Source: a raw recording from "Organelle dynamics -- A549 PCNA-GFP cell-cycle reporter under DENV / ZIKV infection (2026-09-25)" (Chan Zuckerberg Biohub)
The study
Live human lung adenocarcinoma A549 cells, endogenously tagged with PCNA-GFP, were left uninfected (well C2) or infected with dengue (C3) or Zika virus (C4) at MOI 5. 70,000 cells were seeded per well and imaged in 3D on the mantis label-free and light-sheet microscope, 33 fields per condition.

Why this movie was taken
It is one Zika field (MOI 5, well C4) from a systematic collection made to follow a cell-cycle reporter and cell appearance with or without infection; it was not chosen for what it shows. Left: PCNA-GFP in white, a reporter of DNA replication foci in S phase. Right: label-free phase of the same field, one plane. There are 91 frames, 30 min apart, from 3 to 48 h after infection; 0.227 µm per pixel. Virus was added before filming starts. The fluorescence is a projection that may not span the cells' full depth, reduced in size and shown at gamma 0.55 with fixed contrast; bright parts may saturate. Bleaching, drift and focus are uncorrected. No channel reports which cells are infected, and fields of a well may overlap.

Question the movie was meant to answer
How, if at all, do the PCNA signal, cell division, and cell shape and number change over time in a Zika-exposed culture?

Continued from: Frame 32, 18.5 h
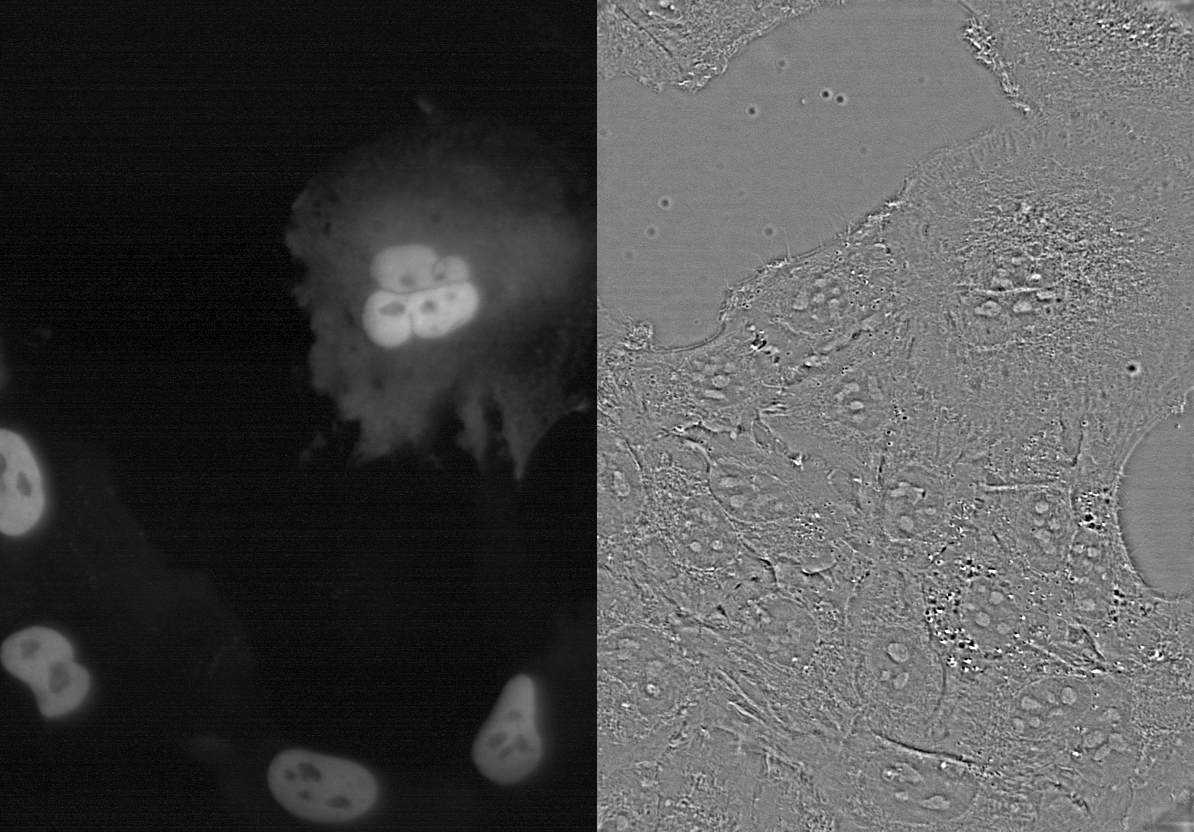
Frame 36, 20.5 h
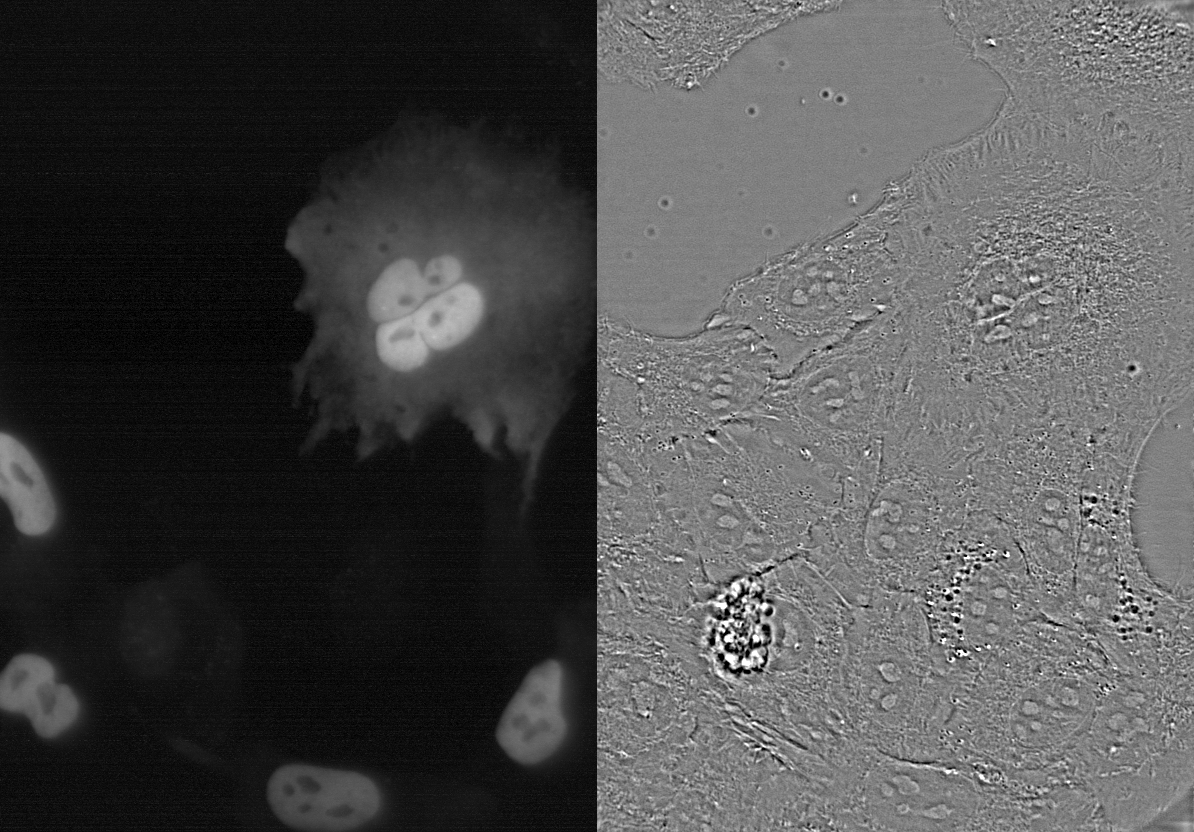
The first probable cell death appears. In the sheet's lower interior, a weakly fluorescent cell collapses between 19.0 and 19.5 h into a refractile ball of blebs. One of two neighbouring nuclei disappears from view, and the faint glow that had spread along the sheet retracts into a round patch. This glow probably comes from thicker cytoplasm rather than new PCNA. Mitotic rounding is possible, but the body still blebs at 20.5 h without splitting into two or respreading, which favours apoptosis, where actomyosin contraction drives the blebbing. The cell may be a daughter of the fourth division, at 10–10.5 h. Zika can kill host cells in other work, but one death cannot be attributed to it here.

The multinucleate cell's nuclei rotate together by 19.5 h, suggesting mechanical coupling within shared cytoplasm. Lower labelled nuclei keep bending, with smooth PCNA and no S-phase foci. The refractile granules regather mostly on one side of their nucleus, so their earlier spread was not progressive.

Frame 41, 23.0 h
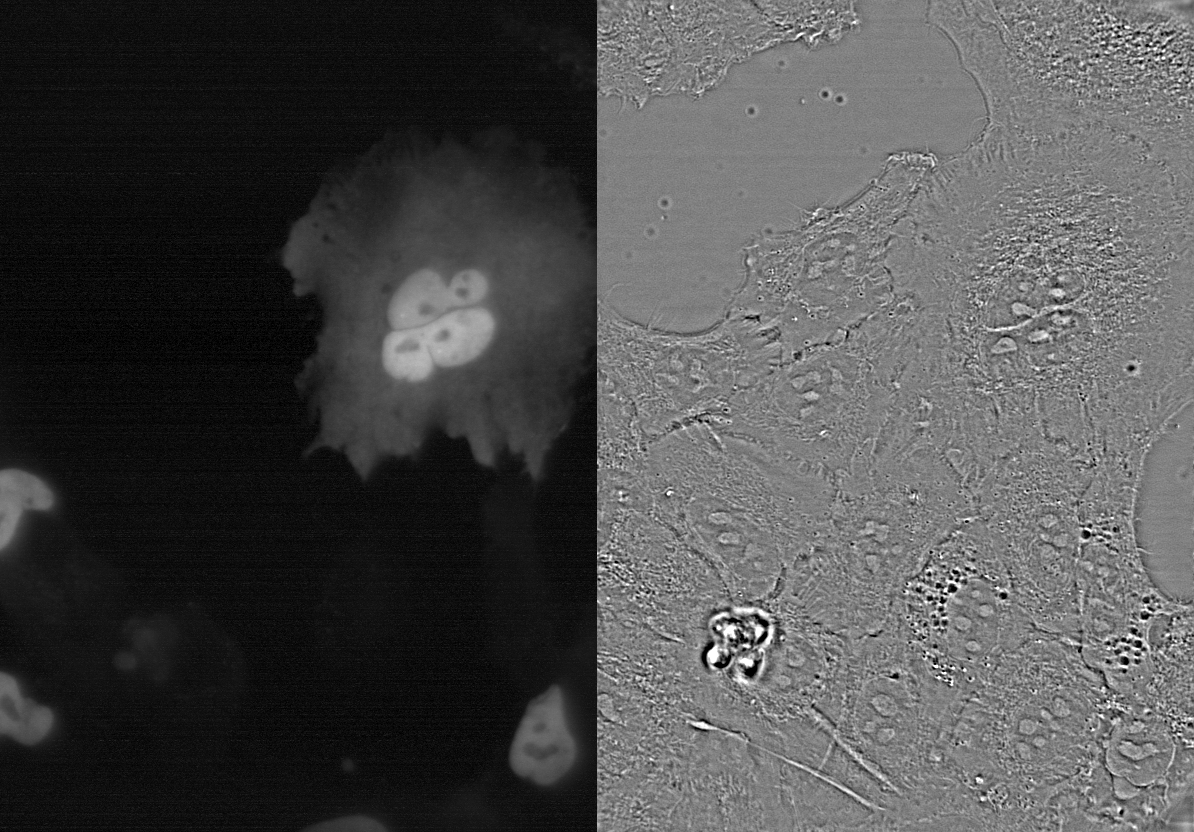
The collapsed cell now looks apoptotic: it has breakdown stages but neither divides nor respreads in four hours. Its many small blebs merge or retract between 21.0 and 21.5 h into a compact lobed body, which by 23.0 h resolves into a few rounded lobes, probably early apoptotic bodies. Its faint glow gathers into matching spots, as expected of condensed cytoplasm. Adjacent cells stay flat, with taut borders converging on the corpse, perhaps as they close beneath it.

The lower labelled cell nearest the opposite free edge develops sharp, rounded contours around and below its nucleus from 22.0 h. These could be vacuoles or local thickening; Zika can induce ER-derived vacuoles in other work, but their origin is unknown here. Its nuclear PCNA persists without S-phase foci, so mitotic breakdown has not occurred.

Another labelled nucleus bends into a hook, probably under mechanical load, and the multinucleate cell retracts its long tail by 21.5 h. No new mitosis is seen.

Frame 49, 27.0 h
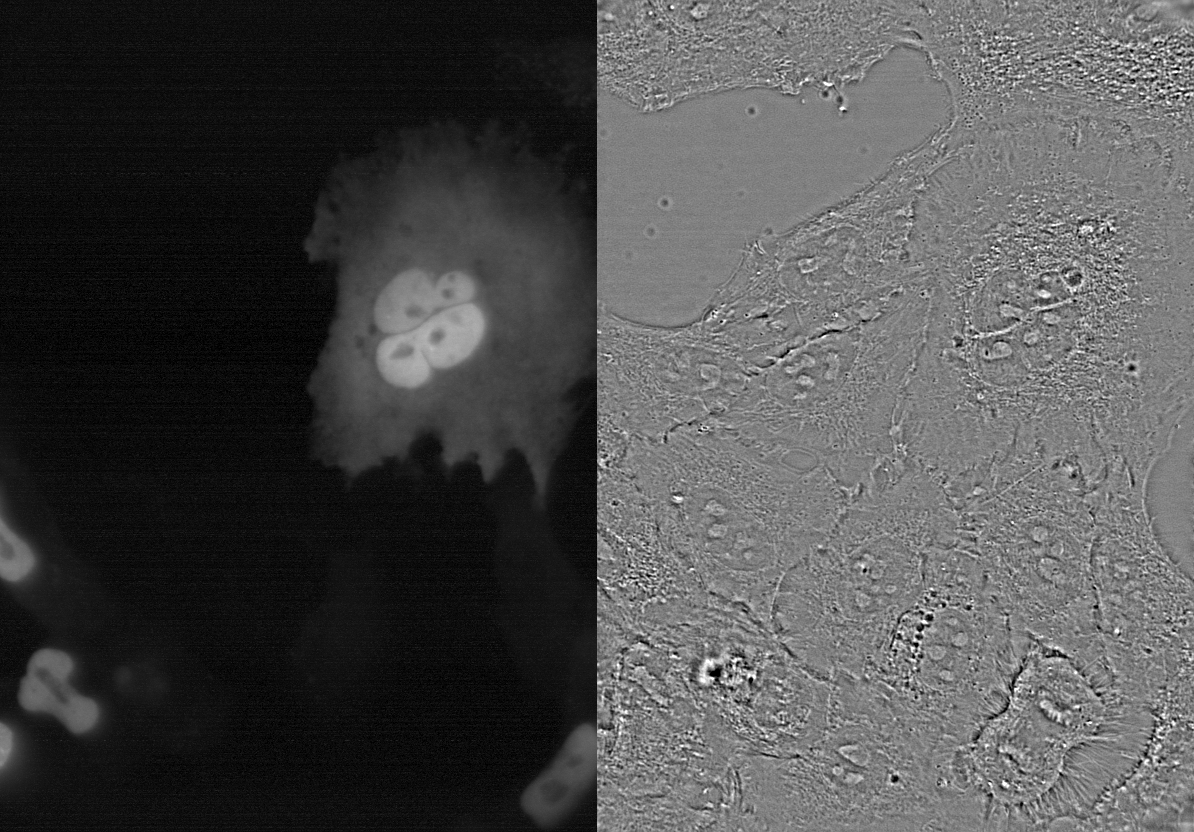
A seventh mitosis takes place at about 27 h, in a flat cell of the lower interior with no detectable PCNA-GFP. It still looks spread at 26.5 h; by 27.0 h it has pulled away from its neighbours, leaving a fan of retraction fibres. The two curved bars inside are probably separated chromosome sets in late anaphase or telophase, so division has resumed after some 11 h without one, though this cell's infection status is unknown.

The apoptotic corpse is being cleared. It stays lobed until 24.5 h, then shrinks sharply by 25.5 h to a small refractile remnant as its faint spots dim. Neighbours may be engulfing it, but fragments could also have detached.

One flat labelled nucleus slides out past the field's lower border by 24.0 h with its PCNA intact, so it leaves by migration, not death. Another, smaller and brighter and without foci, begins to enter from the side by 27.0 h. A lower labelled nucleus becomes dumbbell-shaped around an elongated dark slit, probably a stretched nucleolus or a fold, while PCNA stays smooth without S-phase foci. The multinucleate cell gains small perinuclear vacuoles of uncertain origin.

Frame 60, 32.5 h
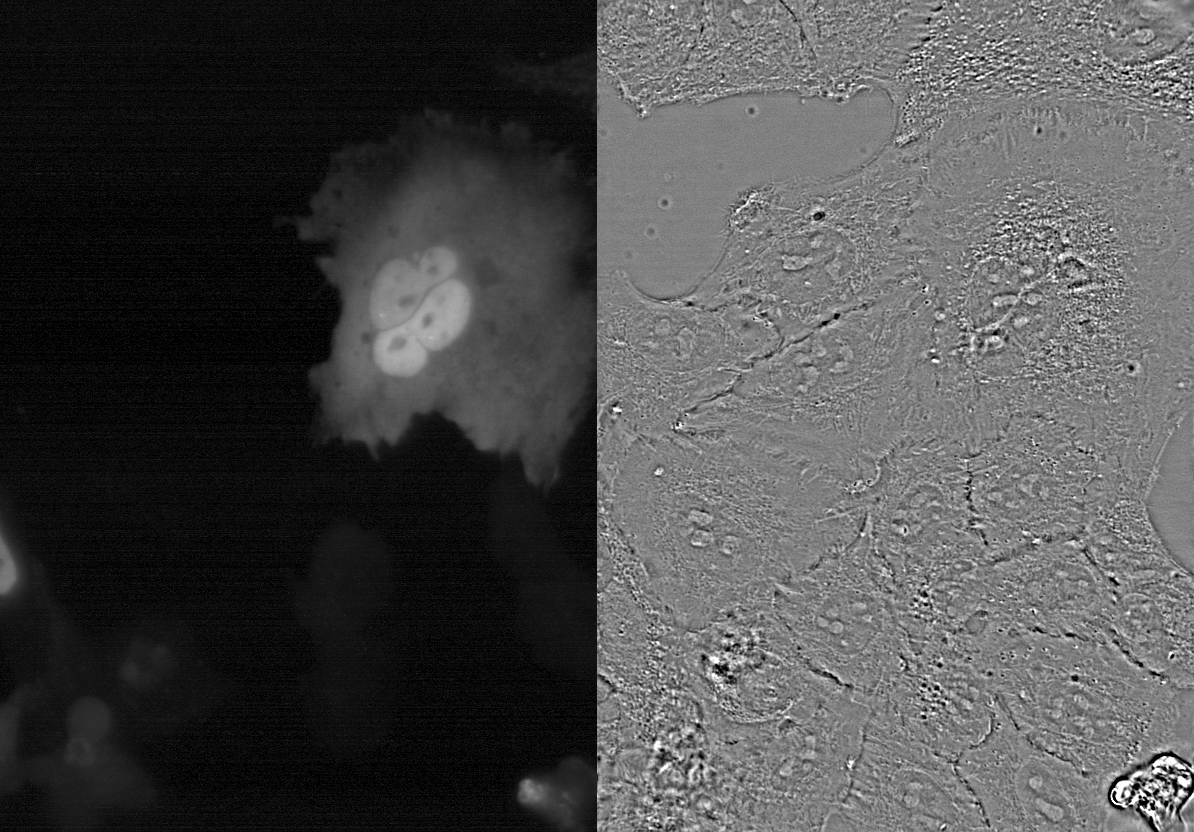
Division surges while death spreads. After the 27 h division, five more probable mitoses follow by 31.5 h, all in cells with little PCNA-GFP. A cell by the bare edge is a smooth sphere at 28.5 h and two rough bodies at 29.0 h. A lower cell contracts at 29.0 h around two condensed masses, and its neighbour at 29.5 h; each then gives way to two flat nuclei with a new border between them. Another has a probable chromosome plate at 30.5 h and is two flat cells by 31.0–31.5 h. The granule-bearing cell is two blebbing bodies at 31.5 h, respread by 32.0 h with granules in both daughters. Such crowding in time suggests a loosely shared cycle phase, not a response to Zika.

Two PCNA-labelled cells collapse without dividing. The cell with the dumbbell nucleus is refractile and blebbing by 30.0 h; its nuclear PCNA compacts, then by 31.5 h spreads dimly through the body, as if nuclear and plasma membranes had become leaky, although proteolysis could contribute. The corner cell is a blebbing mass by 30.5 h, its PCNA in small bright clumps. The bright compact nucleus at the border is gone by 30.0 h, fate unknown. Late Zika toxicity is possible but unproven. The earlier corpse's remnant persists.

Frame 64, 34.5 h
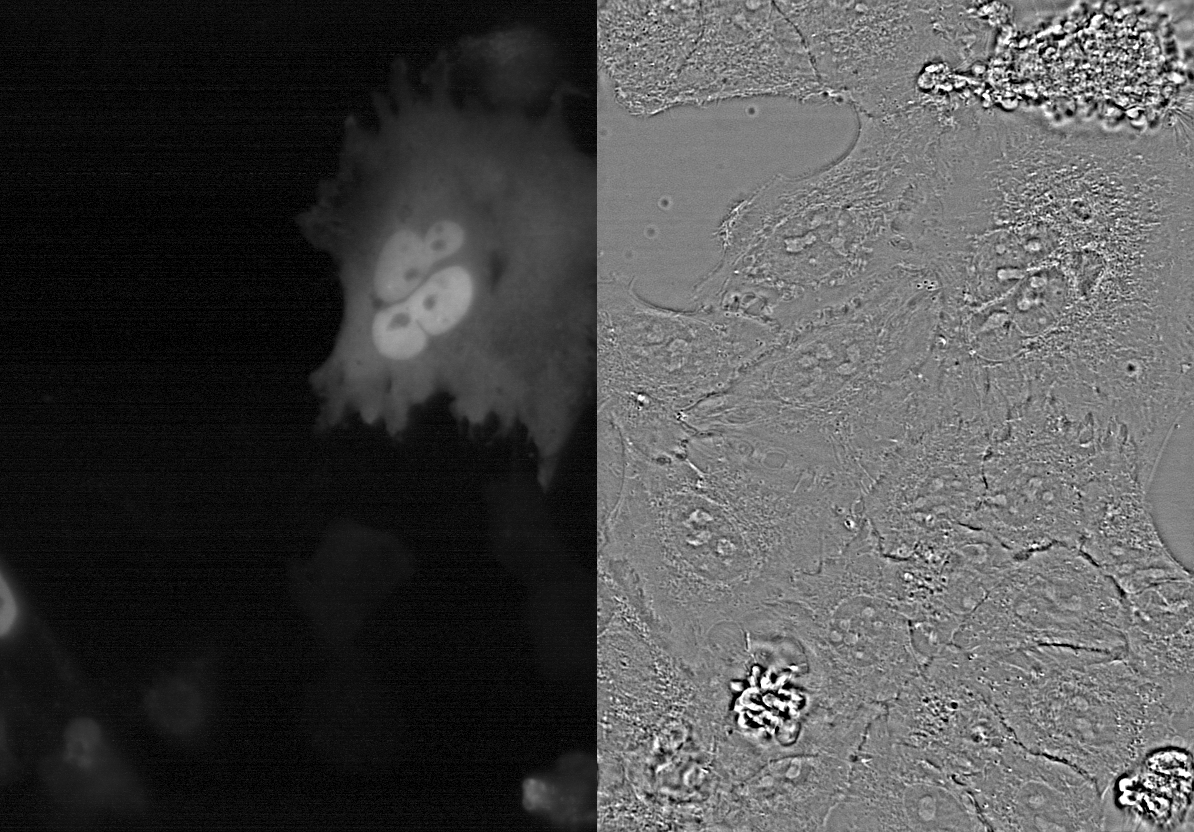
Death now outpaces division: two more weakly labelled cells collapse, and no mitosis is evident. The large granular cell bordering the multinucleate cell is still spread at 33.5 h, blebs across its surface by 34.0 h, and by 34.5 h has contracted into a mass of blebs. Such abrupt actomyosin contraction suits apoptosis, but that outcome is still provisional. In the lower interior, a cell beside refractile material blebs violently at 33.5 h, then compacts into a lobed ball without respreading, so death is likelier than division. Clustering of deaths after 30 h would fit late Zika toxicity, but needs the uninfected well.

The multinucleate cell survives. As its neighbour collapses, its smooth adjoining margin becomes finger-like and extends outward, probably filling vacated substrate or pulled through shared adhesions. Its nuclear PCNA keeps only isolated tiny puncta, not an S-phase pattern.

The labelled corner cell is still a lobed mass after four hours, strengthening the case for death.

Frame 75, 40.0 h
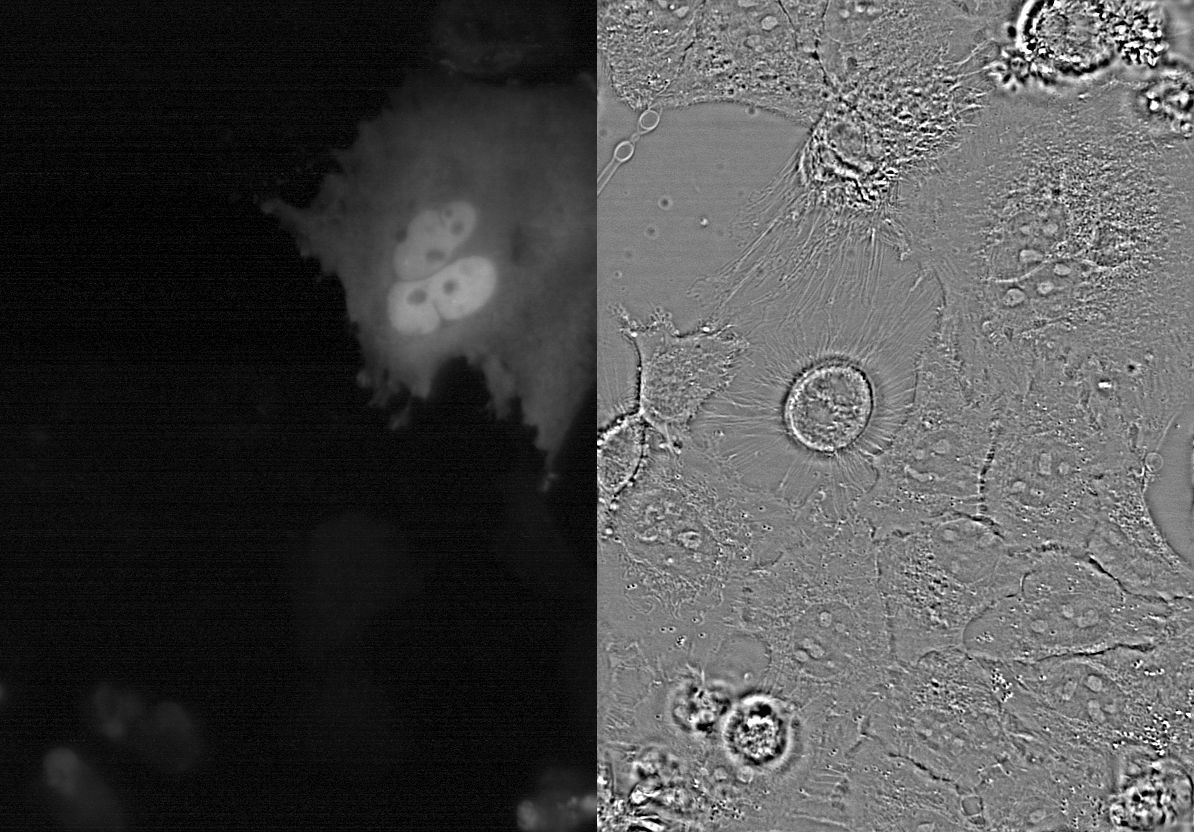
Division returns at 39–40 h, so this Zika-exposed culture has not simply stopped cycling. A flat cell at the bare gap's margin contracts into a spindle by 39.0 h and a sphere by 39.5 h; by 40.0 h a taut border separates a spreading body from a rounded one, most likely new daughters. Its inner neighbour is a smooth sphere on radial retraction fibres at 40.0 h, fitting mitosis. The free-edge cell is pulling in, but is still too granular to tell mitosis from early death. All three lack detectable PCNA-GFP and occupy the area of the 14.5–16 h divisions. They could be those daughters re-entering mitosis after about 24 h, though lineage is untraced.

The two cells that collapsed at 33.5–34.5 h compact and fragment without respreading, supporting death. Another granular body, probably a corpse, lies beside one of them by 39.5 h.

The multinucleate cell's perinuclear vacuole has a sharp rim and excludes PCNA over about 20–35 µm² through 39.5 h, with a smaller one beside it. At 40.0 h the rim is faint but the PCNA-poor patch remains, so the compartment is stable rather than transient; its origin is unknown. Its nuclei still show no S-phase pattern. A labelled cell at the field's border is lost from view by 39.0 h, by migration or death.

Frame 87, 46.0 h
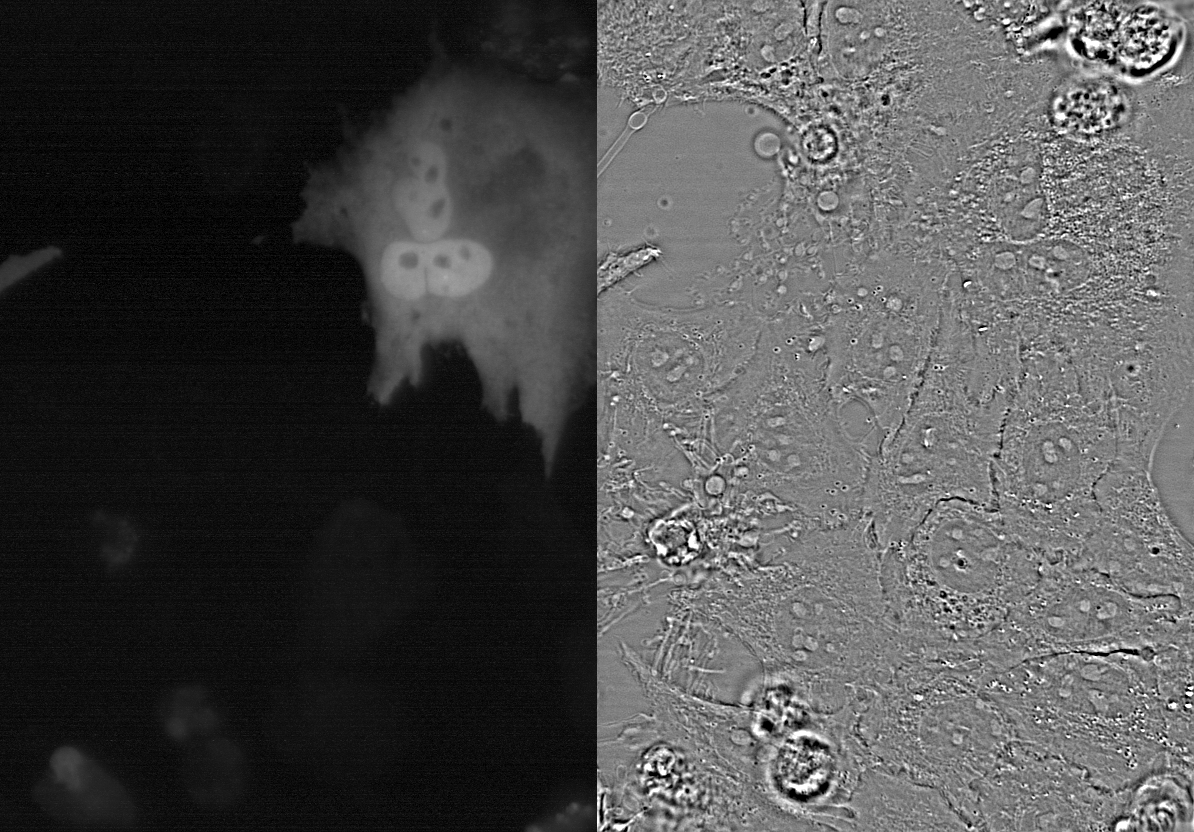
The cells rounding at 40 h part ways: mitosis succeeds in two, while the free-edge cell dies. The smooth sphere is two rough bodies by 40.5 h, then flat cells in which separate nuclei with nucleoli are visible by about 41.5 h, so it divided and respread. The pair beside it also flattens. The granular free-edge cell instead shrinks by 41.5 h to a small round body that never respreads, leaving smooth vesicles, probably apoptotic remnants. Below the flattened pair, another weakly labelled cell collapses between 42.0 and 42.5 h, trailing branched retraction fibres, then shrinks to a refractile blebbed body, so death is likelier than mitosis. Late Zika toxicity remains possible.

The multinucleate cell's nuclei rotate again without an S-phase pattern. Its PCNA-excluding vacuole swells to about 50 µm² at 41–43.5 h, then breaks into several smaller patches by 45.0 h. By 46.0 h a broader, softer-edged PCNA-poor zone of about 100 µm² lies farther out, over granular cytoplasm with no vacuole rim. Crowded organelles may be excluding PCNA there, although a viral origin cannot be tested. A PCNA-labelled cell reaches in from the field's border at about 42.5–44 h and extends a ruffled process into the bare gap from 44.5 h.

